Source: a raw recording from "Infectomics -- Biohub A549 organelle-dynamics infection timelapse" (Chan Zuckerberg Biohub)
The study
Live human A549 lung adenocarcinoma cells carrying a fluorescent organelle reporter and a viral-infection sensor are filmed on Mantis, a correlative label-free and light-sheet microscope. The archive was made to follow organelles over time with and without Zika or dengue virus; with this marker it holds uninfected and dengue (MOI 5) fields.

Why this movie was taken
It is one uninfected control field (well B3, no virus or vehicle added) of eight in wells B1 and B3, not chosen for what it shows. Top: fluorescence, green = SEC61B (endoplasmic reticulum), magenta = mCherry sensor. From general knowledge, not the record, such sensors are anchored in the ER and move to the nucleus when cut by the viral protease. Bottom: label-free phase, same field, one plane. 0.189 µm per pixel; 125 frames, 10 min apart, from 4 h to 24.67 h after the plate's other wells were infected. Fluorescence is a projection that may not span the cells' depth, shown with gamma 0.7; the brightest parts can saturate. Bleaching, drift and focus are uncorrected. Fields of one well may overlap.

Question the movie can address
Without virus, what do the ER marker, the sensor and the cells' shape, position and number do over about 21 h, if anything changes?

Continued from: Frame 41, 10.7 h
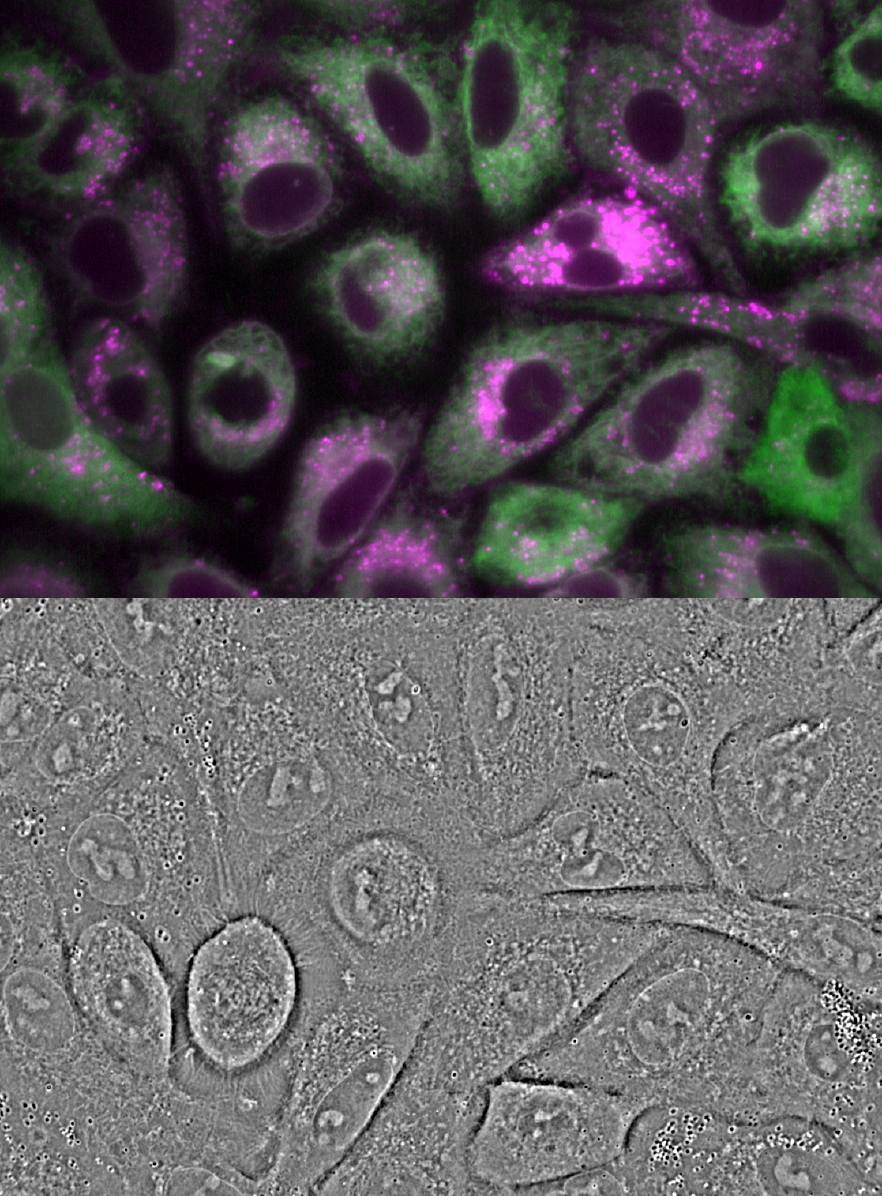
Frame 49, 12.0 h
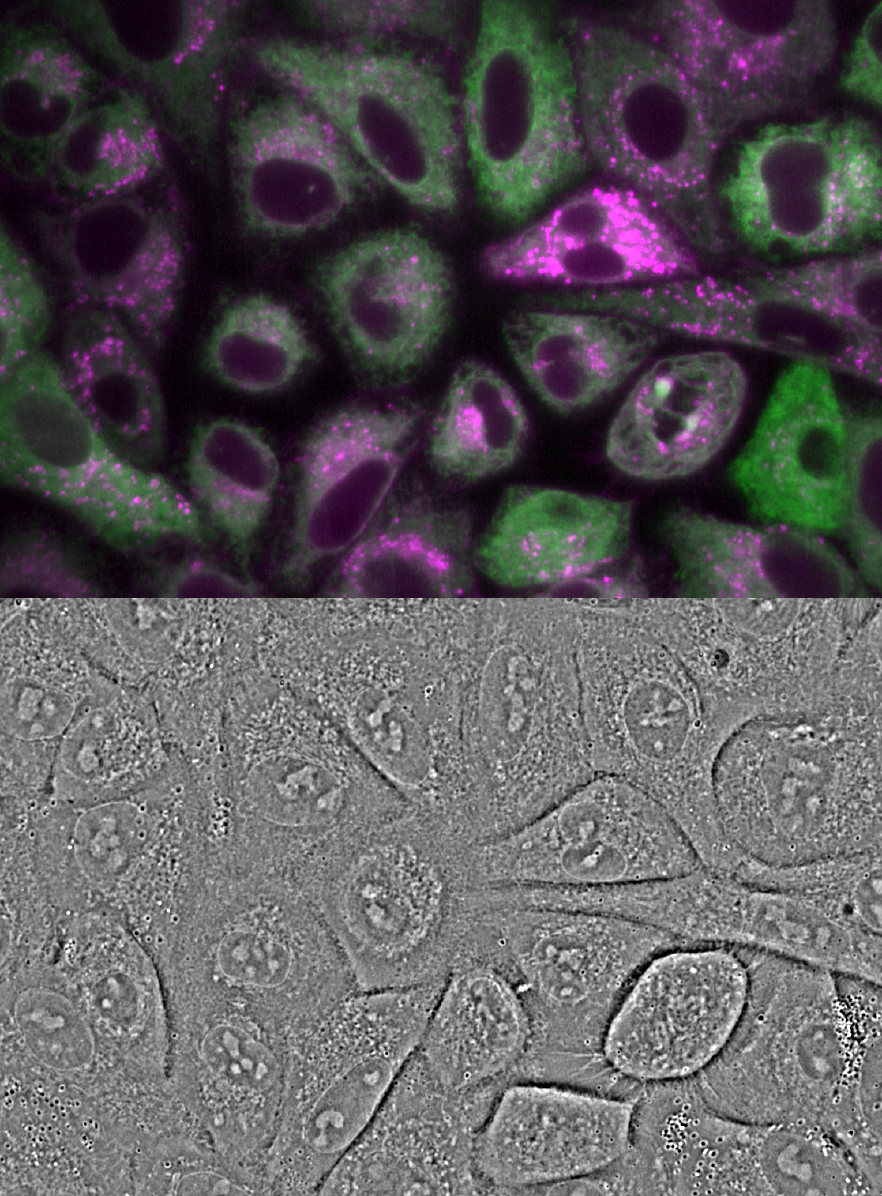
Three mitoses now dominate this uninfected field. The oval cell divides within 10 min of 10.7 h, so it was then close to anaphase. Its blebbing daughters settle by 11.2 h, and by 12.0 h have flattened, with distinct nucleoli.

The left central neighbour loses its nuclear outline by 10.8 h, rounds by 11.0 h and forms two blebbing daughters by 11.5 h. Their nuclei look lobed at 11.8 h and one is more unified by 12.0 h, probably as chromatin finishes merging inside new envelopes. One daughter carries the larger sensor cluster, so the puncta are inherited unevenly. The right neighbour loses its outline in phase by 11.8 h and is round by 12.0 h.

Bright SEC61B patches appear in all three mitotic cells and are gone from the four daughters formed so far. Sensor is raised in them too, as expected if stacked ER concentrates both ER-anchored proteins. Sensor haze, low in the spindle zone, returns in daughter nuclei, supporting re-import of a leaked soluble pool. Interphase nuclei show no clear gain.

The elongated cell's nucleus turns back and moves about 9 µm toward its persistent tip.

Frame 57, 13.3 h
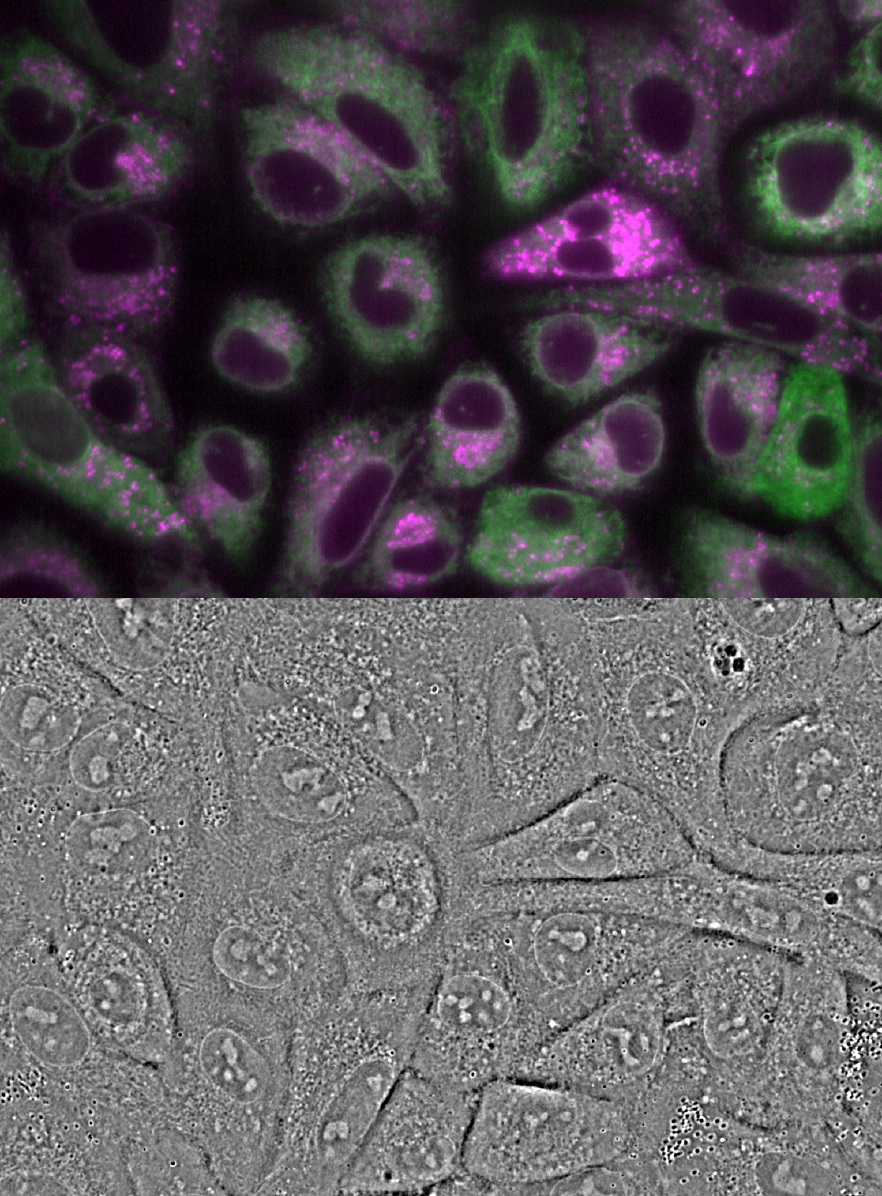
The right central neighbour completes mitosis and its daughters rebuild interphase architecture. At 12.2 h its SEC61B-labelled ER still curves in layers around a membrane-free spindle zone; at 12.3 h phase resolves two separated chromosome plates and a furrow between them, and by 12.5 h two angular daughters lie apart. Their lobed nuclei become smooth, single profiles by 13.2 h, as in the left neighbour's daughters, supporting gradual merging and inflation of chromatin inside new envelopes. One daughter briefly keeps a small bright SEC61B patch, lost by 12.7 h, so this ER stacking can outlast cleavage.

The sensor-rich-crescent cell at the lower edge also divides. It rounds by 12.7 h without a nuclear outline, and by 13.0 h respreads around a narrow ER-free bar of chromatin with puncta clustered beside it, the appearance of a newborn daughter; its sister is out of view.

The large round cell at centre draws in its border, and its nucleus is notched beside sensor puncta, perhaps indented by the centrosome region. The elongated cell's nucleus continues about 6–7 µm toward its tip. Faint haze returns in daughters, but interphase nuclei still accumulate no sensor.

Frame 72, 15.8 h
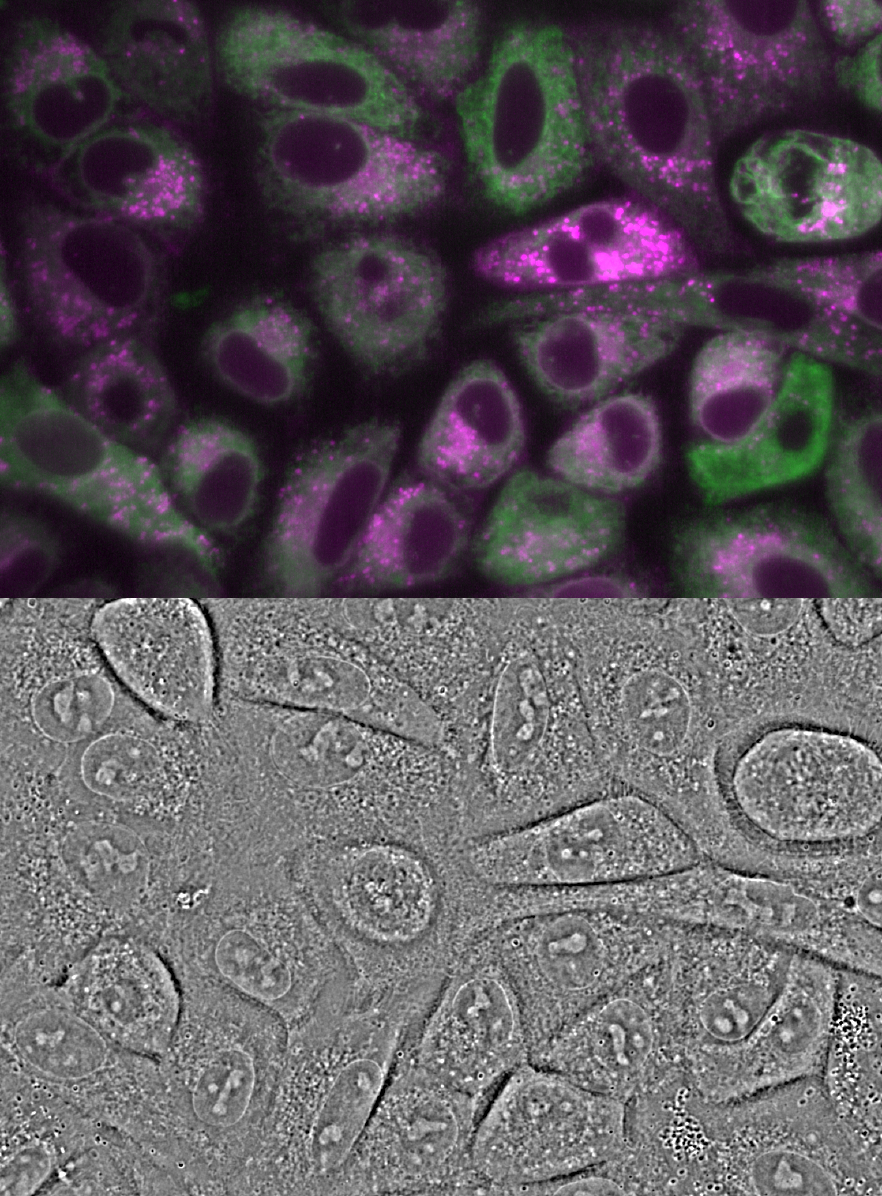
Mitosis continues at three margins of the field. The cell at the lower left corner loses its nuclear outline and rounds on retraction fibres by 14.3 h, blebs strongly at 14.7 h and is two apposed daughters by 14.8 h.

The cell at the upper left still has an intact nucleus at 14.7 h; at 14.8 h ER breaks into it, and by 15.0 h the cell detaches its margins. It rounds at the edge of the view, blebs at 15.7 h and by 15.8 h respreads around a narrow, curved ER-free bar, the compact chromatin of a newborn daughter. It has almost certainly divided, with its sister out of view.

The large, round SEC61B-bright cell at the upper right follows. Its nucleus is still rimmed at 15.7 h, though dented beside the puncta; at 15.8 h its ER forms curved sheets and loops around an irregular dark zone. Envelope breakdown therefore fits within 10 min, and this is probably prometaphase. The sensor haze is weaker in the dark zone than in intact nuclei, again supporting a leaked soluble pool.

The SEC61B-bright cell at the lower right, beside one of the right neighbour's daughters, extends a broad process about 11 µm along it, and that daughter's nucleus turns and broadens, perhaps pushed. In the central round cell, ER and puncta now overlie the notched nucleus, whose phase outline persists, arguing against breakdown. Interphase nuclei still gain no sensor.

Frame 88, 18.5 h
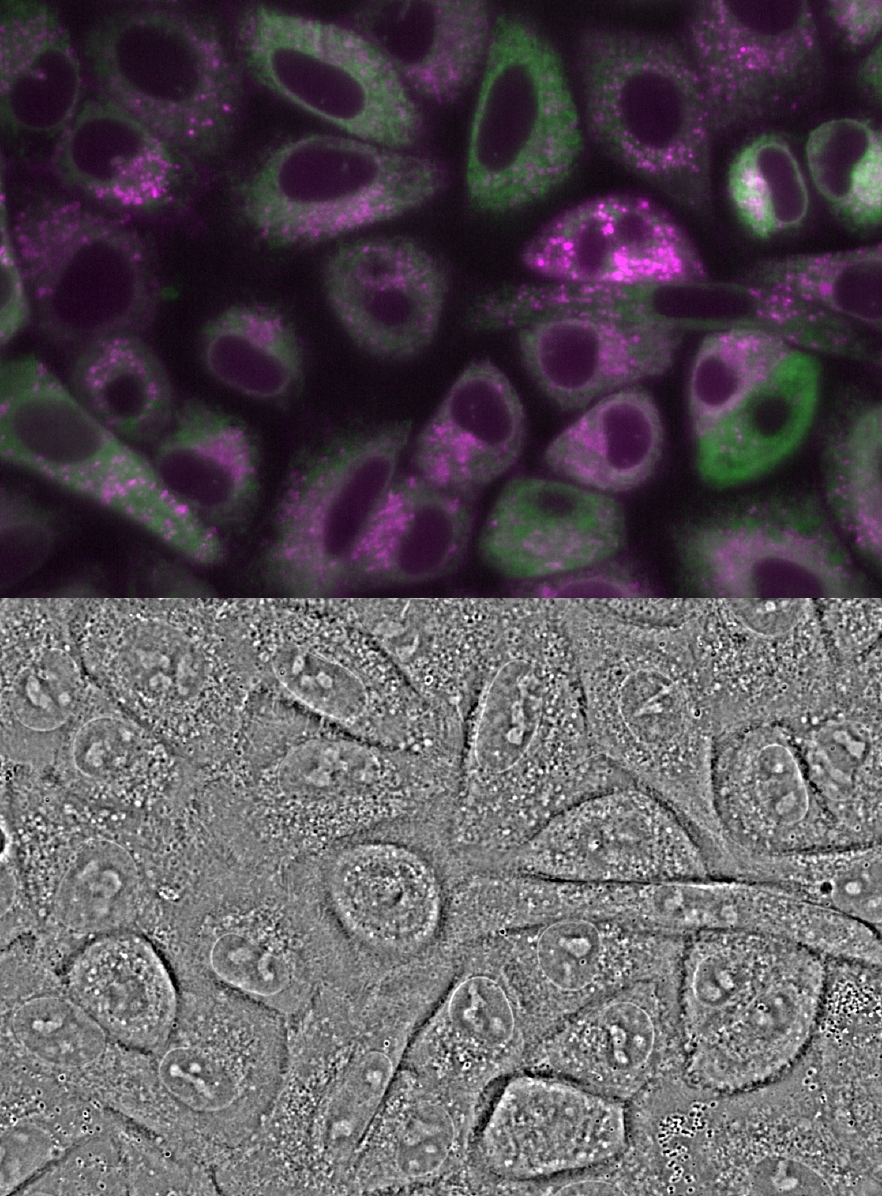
The SEC61B-bright cell at the upper right completes division. By 16.3 h two daughters each hold a narrow ER-free chromatin zone, and by 16.7 h SEC61B rims compact nuclei. One nucleus is clearly lobed at 17.2 h, then both are smooth and elongated by about 18 h, again suggesting gradual chromatin merging and import. The nuclei settle beside the shared border while dense ER and sensor puncta occupy the opposite sides. This mirror arrangement probably reflects centrosome and Golgi position inherited from the spindle axis.

The newborn daughter at the upper left follows the same course: its ER-free bar becomes a small lobed nucleus by 16.2 h and a large, smooth one by about 17.2 h as the cell flattens. Its sister still has not come into view.

The elongated cell's nucleus moves about 14 µm toward its persistent tip after 16.7 h, supporting reversible traction. Beside it, the sensor-rich cell withdraws its tapered end about 8 µm, mainly between 17.2 and 18.0 h, and becomes dome-shaped. Interphase nuclei, including the new daughters', show no clear sensor accumulation.

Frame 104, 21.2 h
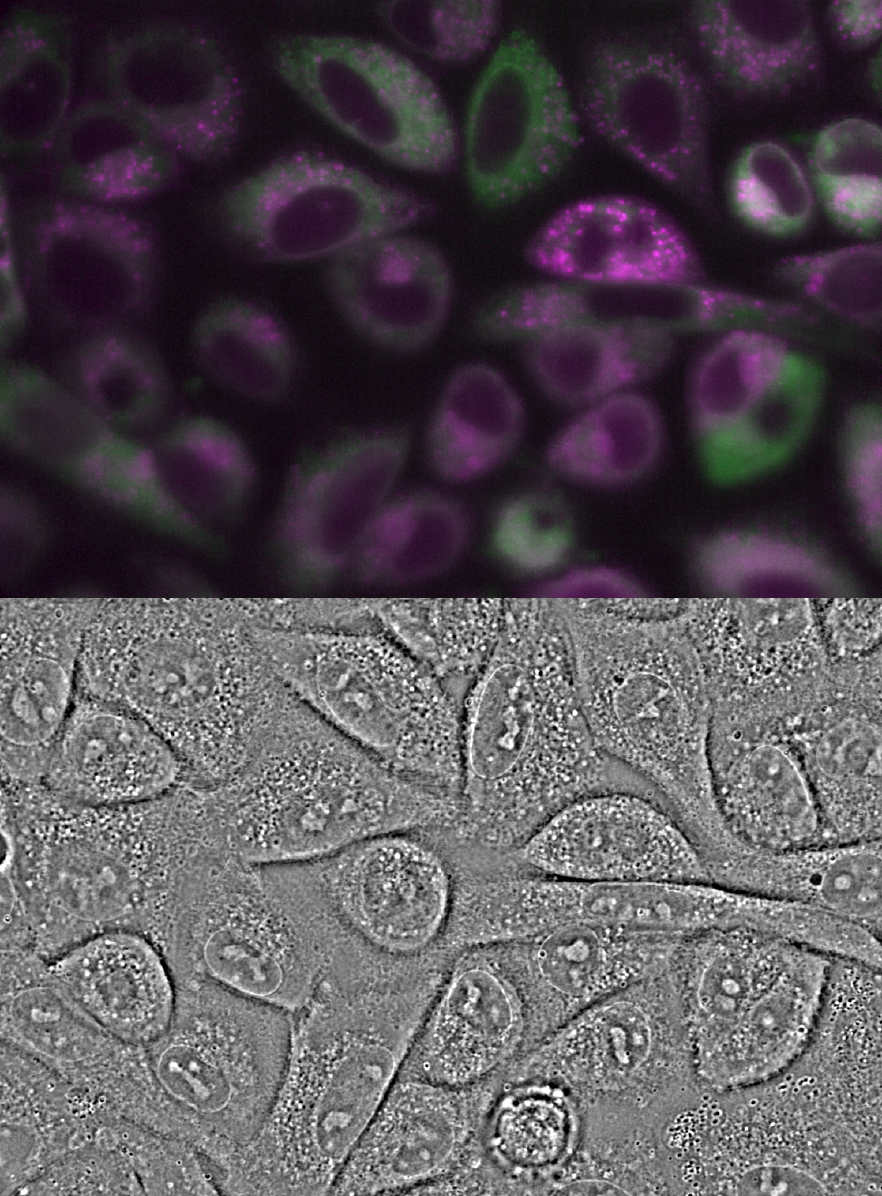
The very bright SEC61B cell near the lower edge, which contracted and relaxed repeatedly earlier and is now angular, dies, showing that death as well as division alters this uninfected population. Its margins stay intact through 19.5 h, but at 19.7 h it has collapsed into a mass of blebs, so the collapse fits within 10 min. By 20.3 h the remnant is rounded, and by 21.2 h it is a refractile sphere about 13 µm across, down from a cell roughly 26 µm long, with fewer blebs. SEC61B-bright fragments at its rim suggest that ER entered blebs or debris. Shrinkage and blebbing without daughters favour apoptosis over mitosis or swelling lysis, though caspase activity and membrane integrity are untested and the trigger is unknown.

In the central round cell, sensor puncta gather into a compact cluster beside the notched nucleus, supporting the centrosome reading. The nucleus of the compact cell above it moves about 7 µm toward it as their border sharpens. The elongated cell's nucleus travels about 13 µm further toward its tip and then stops by about 20 h, alongside the sensor-rich cell.

At 21.2 h fluorescence defocus blurs the ER and nuclei, so nuclear haze there is not evidence of sensor entry; the clearer frames show none.

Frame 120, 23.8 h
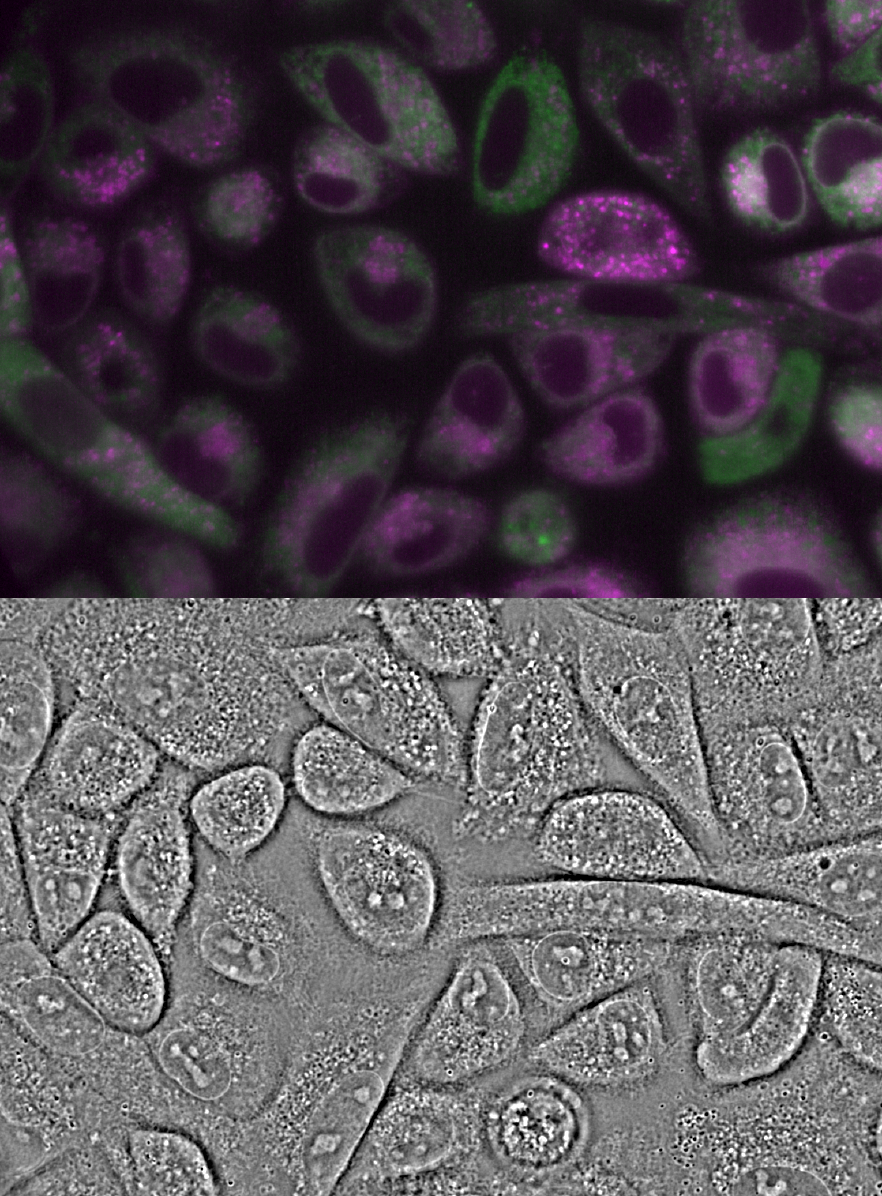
Two neighbouring cells on the left divide almost together, so this uninfected sheet is still proliferating late in the movie. The far-left one, flat at 22.0 h, is rounded with retraction fibres and no nuclear outline by 22.2 h, blebs at 22.7 h and is two daughters by 22.8 h. The cell above the central round cell pulls in its margins by 22.0 h, rounds by 22.3 h, furrows and blebs strongly at 23.0 h and is two compact daughters by 23.2 h. Both exclude ER and sensor puncta from a central spindle zone. Their blebbing probably reflects cortical contraction during cleavage and resolves, unlike that of the dying cell. A third cell, cut by the right edge, retracts from 22.7 h, is rounded at 23.0 h with puncta displaced outward and then respreads; it probably divides too, but most of it is out of view.

The dead cell throws out a last large protrusion at 22.0 h, then becomes a smooth sphere. Its remaining SEC61B dims and gathers into bright foci, consistent with ER breakdown or condensation.

The SEC61B-bright cell at the lower right narrows into a crescent against its neighbour. The sensor-rich cell's puncta spread over its nuclear region, probably because the cell is thick. With focus restored by 21.7 h, clearly resolved interphase nuclei remain sensor-poor.

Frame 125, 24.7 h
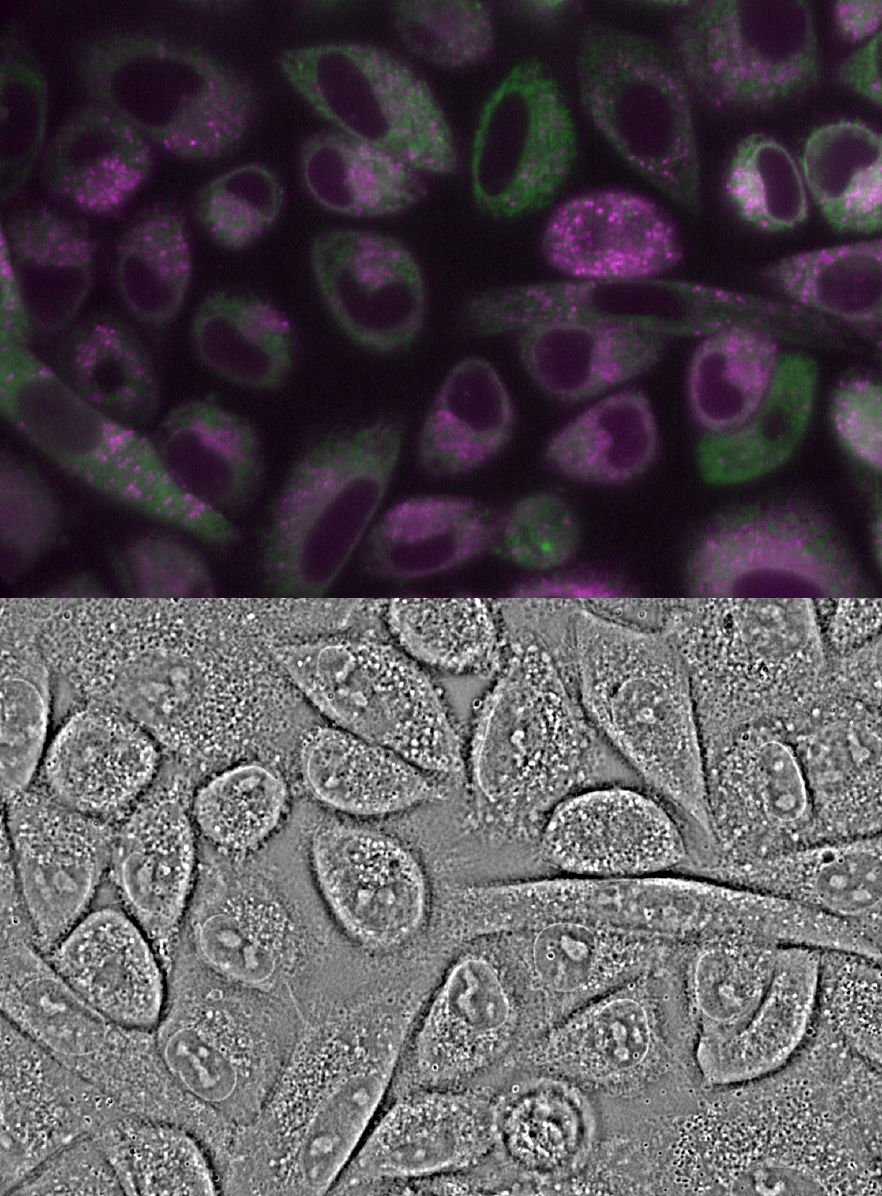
The latest two sisters above the central round cell return to interphase at different speeds. At 23.8 h the right one already has a notched nucleus, while ER hides its sister's. By 24.7 h the right sister has flattened around a larger nucleus with puncta gathered alongside, whereas the left one shows a dark nucleus from about 24.3 h but stays rounded. Unequal adhesion or crowding probably explains the lag, since they left mitosis together.

The sensor-rich cell withdraws its pointed end by about 3 µm before 24.3 h. The very bright SEC61B crescent broadens and partly uncovers its nucleus, another reversible shape change. The dead cell's remnant dims further but persists, with no sign of clearance by neighbours.

Over 21 h without virus, then, ER pattern and puncta change mainly with division, death, cell thickness and focus. Clearly resolved nuclei never accumulate sensor, supporting a low background, although this field cannot test the sensor's response to protease.

